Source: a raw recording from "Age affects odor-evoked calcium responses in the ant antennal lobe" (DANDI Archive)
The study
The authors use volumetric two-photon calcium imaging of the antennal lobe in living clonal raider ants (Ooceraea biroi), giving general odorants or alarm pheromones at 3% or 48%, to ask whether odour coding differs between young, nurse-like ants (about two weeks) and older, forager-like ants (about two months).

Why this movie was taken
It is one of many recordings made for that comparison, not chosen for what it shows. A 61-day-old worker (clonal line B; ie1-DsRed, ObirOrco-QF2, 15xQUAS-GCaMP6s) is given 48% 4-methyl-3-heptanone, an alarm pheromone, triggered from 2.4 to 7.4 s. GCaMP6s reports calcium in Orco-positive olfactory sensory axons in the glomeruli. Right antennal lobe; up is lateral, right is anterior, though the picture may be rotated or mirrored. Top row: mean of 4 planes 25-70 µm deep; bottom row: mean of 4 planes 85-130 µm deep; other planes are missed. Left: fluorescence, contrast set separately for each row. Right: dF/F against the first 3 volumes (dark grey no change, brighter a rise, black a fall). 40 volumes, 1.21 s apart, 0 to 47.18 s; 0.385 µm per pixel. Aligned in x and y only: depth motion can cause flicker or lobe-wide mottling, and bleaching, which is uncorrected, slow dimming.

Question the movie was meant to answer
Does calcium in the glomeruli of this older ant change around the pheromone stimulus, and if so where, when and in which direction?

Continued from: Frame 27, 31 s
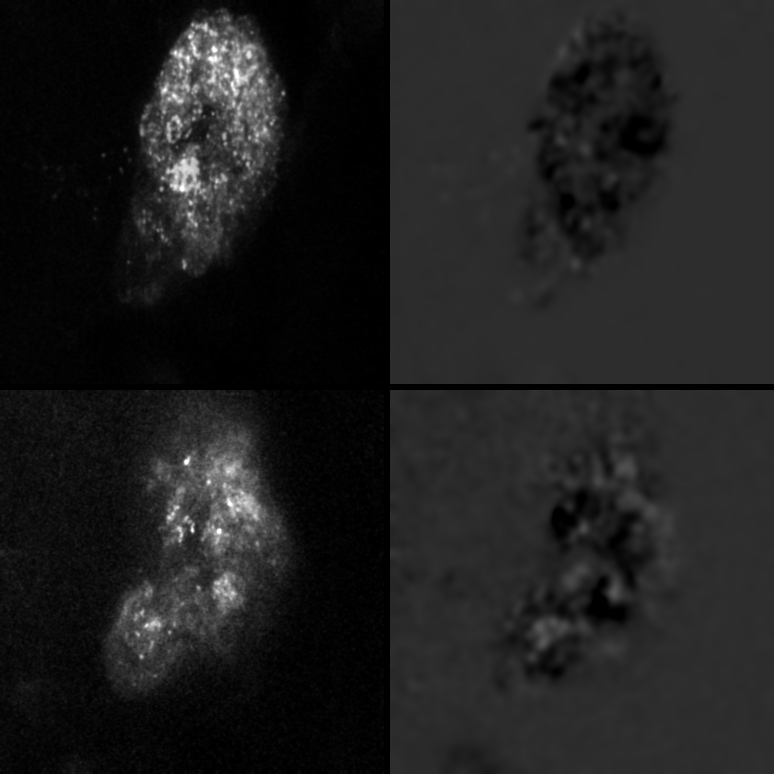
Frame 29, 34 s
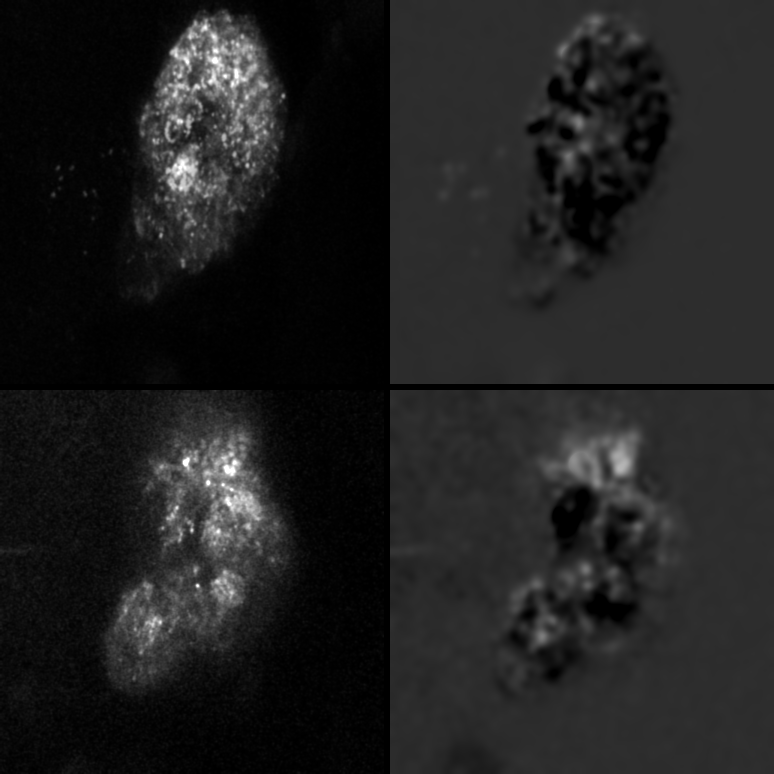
The antennal lobe swings once more to the depth it reached at 22 s and 27 to 29 s, now 25 to 26 s after the valve closed, so this is another round of motion rather than a late pheromone response. Most of the shift comes between 31 and 33 s. The deep lateral end turns to strong gain and resolves into a filled cluster beside a rim. Superficially, losses deepen, the second axon ring returns beside the core, and puncta reappear outside the lobe. The posterior axons, already in loss, keep dimming slowly rather than following each swing. The swings recur at uneven intervals, so no muscle or pumping rhythm can be read from them, and 1.21 s sampling could disguise a faster one.

The anterior superficial patch opens into a ring of loss and then merges with losses around it; this change of form with depth weakens local inhibition. The deep anterior glomerulus shows only small spots of gain above broad medial loss and is now just 6 to 11% above its surroundings relative to the start, so little of its response remains. The bright compact glomerulus shows no clear rise.

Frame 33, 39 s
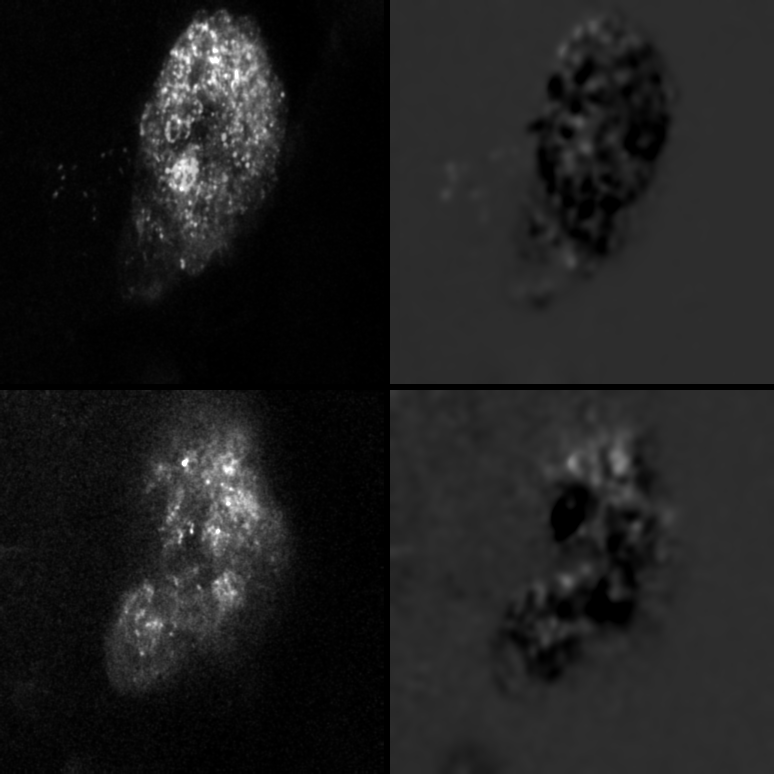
The antennal lobe now lingers near the depth it reached at 33 to 34 s instead of rocking fully back, some 28 to 32 s after the valve closed. The deep lateral end keeps its gain through 36 s, weakens at 38 s and partly recovers at 39 s without becoming loss. Posterior axons stay in loss, and superficially the second axon ring and outside puncta persist. The motion is probably irregular.

At 38 to 39 s, sensory axons in the medial cluster lose most of their gain while the lateral end regains some. Tilt or a small depth shift would explain this opposition; bleaching may add to the losses. The deep anterior glomerulus regains a slight lateral gain at 36 to 38 s, then falls almost wholly into loss at 39 s, though its axon cluster is still in view. The axons around it dim in the same volume, and it stays about 10% brighter than them relative to the start, so this fall belongs mainly to the lobe. At most a small remnant of its response is left.

The anterior superficial patch is a ring of loss again, and the bright compact glomerulus shows no clear rise.

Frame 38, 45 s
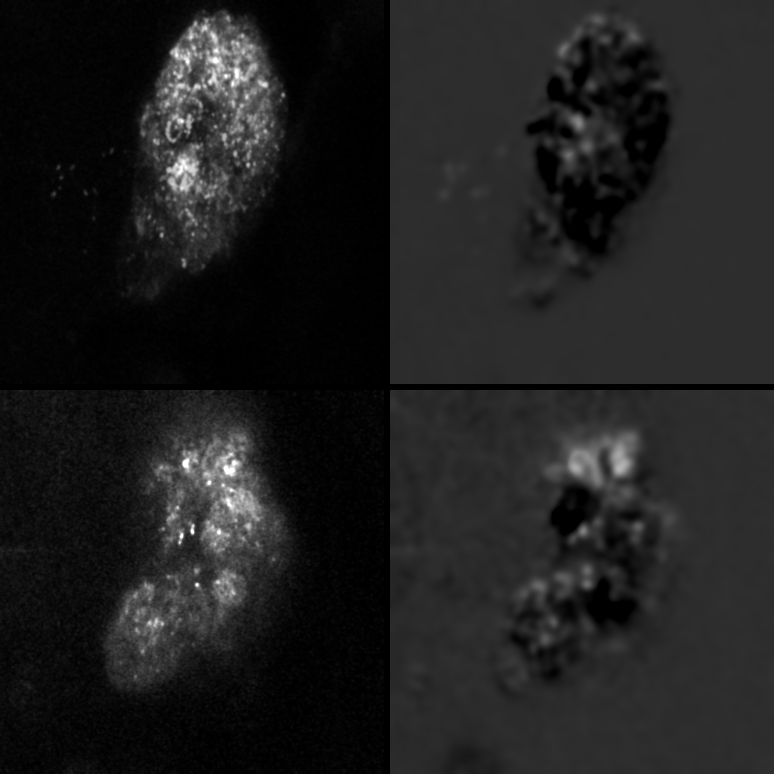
The antennal lobe stays near the depth it reached at 33 s, now 33 to 38 s after the valve closed, with only small wobbles and no new pheromone response. Deep sensory terminals at the lateral end gain strength to 41-42 s, dip at 44 s and recover at 45 s, resolving into a rim-like ring beside a filled cluster, as at 29 and 33 s. The same glomerular layout returning at that depth suggests different tissue in the planes better than late calcium entry. The posterior axons remain at about two-thirds of their starting brightness whatever the lateral end does.

The superficial axons show deeper losses at 40-42 s, partly recover at 44 s and lose again at 45 s, moving opposite to the lateral gain. The second ring and outside puncta persist, so the lasting part of this loss is probably depth plus bleaching; inhibition is not needed.

The deep anterior glomerulus remains in loss although its axon cluster is clear. From 41 s it is level with its surroundings, both about a fifth to a quarter below the start, so its long response has faded and the remaining loss is shared by its neighbours. The bright compact glomerulus shows no clear rise.

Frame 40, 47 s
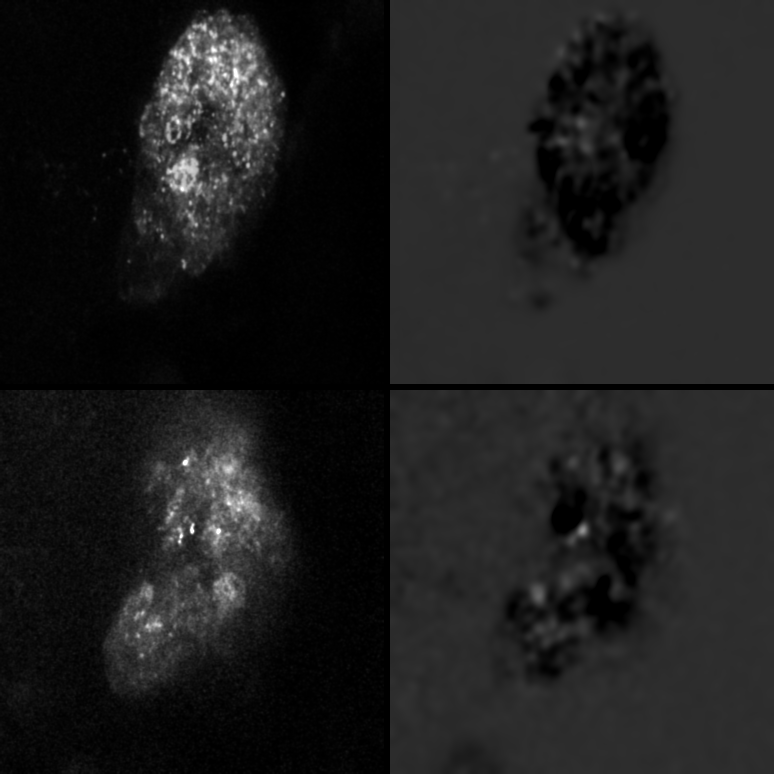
The antennal lobe holds still from 45 to 46 s, then jolts in depth in the last volume, about 40 s after the valve closed. Sensory terminals at the deep lateral end lose nearly all their gain as the rim and filled cluster blur; superficially, the second axon ring and outside puncta fade too. A large calcium rise would leave GCaMP6s more slowly, and its decay would not remove structures in both layers at once. The return is incomplete: posterior axons stay in loss and superficial terminals end about 20% below their start, suggesting lasting displacement plus bleaching.

The deep anterior glomerulus ends in loss along with its surroundings, and the bright compact one never clearly rose. In this older ant, then, the pheromone probably drove one deep anterior glomerulus: it rose from 6 s, was strongest at about 12 to 15 s and faded over the next 25 s or so. Motion distorts that response here, but the matching glomerulus rises and fades similarly in a steadier recording of the same ant. A widespread, strong input looks unlikely in these planes; other sparse inputs, or inputs in missed planes, remain possible.

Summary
Olfactory sensory neurons carry odour signals from the ant's antenna to glomeruli in the antennal lobe, where GCaMP6s reports calcium in their axon terminals. At 0 s the terminals fluoresce at rest, densely in the superficial lobe and in separate clusters deeper. Most deep terminals dim at 2 s, as the valve is triggered. The whole lobe then jumps 9 to 10 µm at 4 s and largely returns by 5 s, so tissue movement dominates the start of the stimulus. One compact deep anterior glomerulus rises from 6 s and is strongest at about 12 to 15 s, roughly 30 to 35% brighter relative to its surroundings than before. It then fades slowly, level with them again from about 41 s. From about 15 s the lobe rocks irregularly in depth: its deep lateral end alternates between gain and loss as different axon layers enter the planes. It lingers near one depth from 33 to 46 s, then jolts again at 47 s. Posterior deep axons and superficial terminals dim progressively, probably through lasting displacement plus bleaching. The bright compact superficial glomerulus never clearly rises.

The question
Probably yes, in one glomerulus. The deep anterior glomerulus brightens from 6 s, peaks at about 12 to 15 s and declines over the next 25 s or so. Loss along its flank (22 and 31 s) shows that motion distorts it here. However, in another, steadier recording of the same ant with the same pheromone, the matching glomerulus rises from 5 to 6 s and fades just as slowly, and two other old ants each show one strongly rising deep anterior glomerulus. Its final loss (47 s) is shared by its surroundings. Odour specificity is not settled: in this ant's propionic acid recording a nearby cluster also brightened, intermittently and with paired loss, which looks more like motion. Decreases at the deep lateral end (6 s) reverse to gain (22 s), which favours motion over inhibition. A strong, widespread response looks unlikely in these planes. A brief response masked by the 4 s jolt, other sparse ones, or ones in missed planes remain possible. One ant cannot address age.

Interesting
1. The anterior glomerulus's signal outlasts the 5 s valve opening by more than 15 s, far longer than GCaMP6s itself should need. Lingering pheromone or prolonged firing of its sensory neurons could sustain it. The long response is likely, its cause is unknown. Measure odour clearance with a photoionisation detector, and record from the antenna.

2. The lobe jolts at 4 s, while the valve is open. The ant may be making a motor reaction to the alarm pheromone or to the air pulse, but similar jolts occur long after the odour, as at 47 s, and this ant's steadier recording has none at 4 s yet jolts at 40 and 46 s. The jolt is certain, its cause is not. Film the antennae and head, and compare repeated pheromone and clean-air trials.

3. A superficial anterior patch stays in loss after the stimulus, ring-shaped at 22 s, filled at 31 s and larger at 47 s. Presynaptic inhibition of sensory terminals could do this, but depth change and bleaching are more likely (low confidence in inhibition). Realign in three dimensions against a calcium-insensitive label, and repeat with clean air and GABA-receptor blockers.

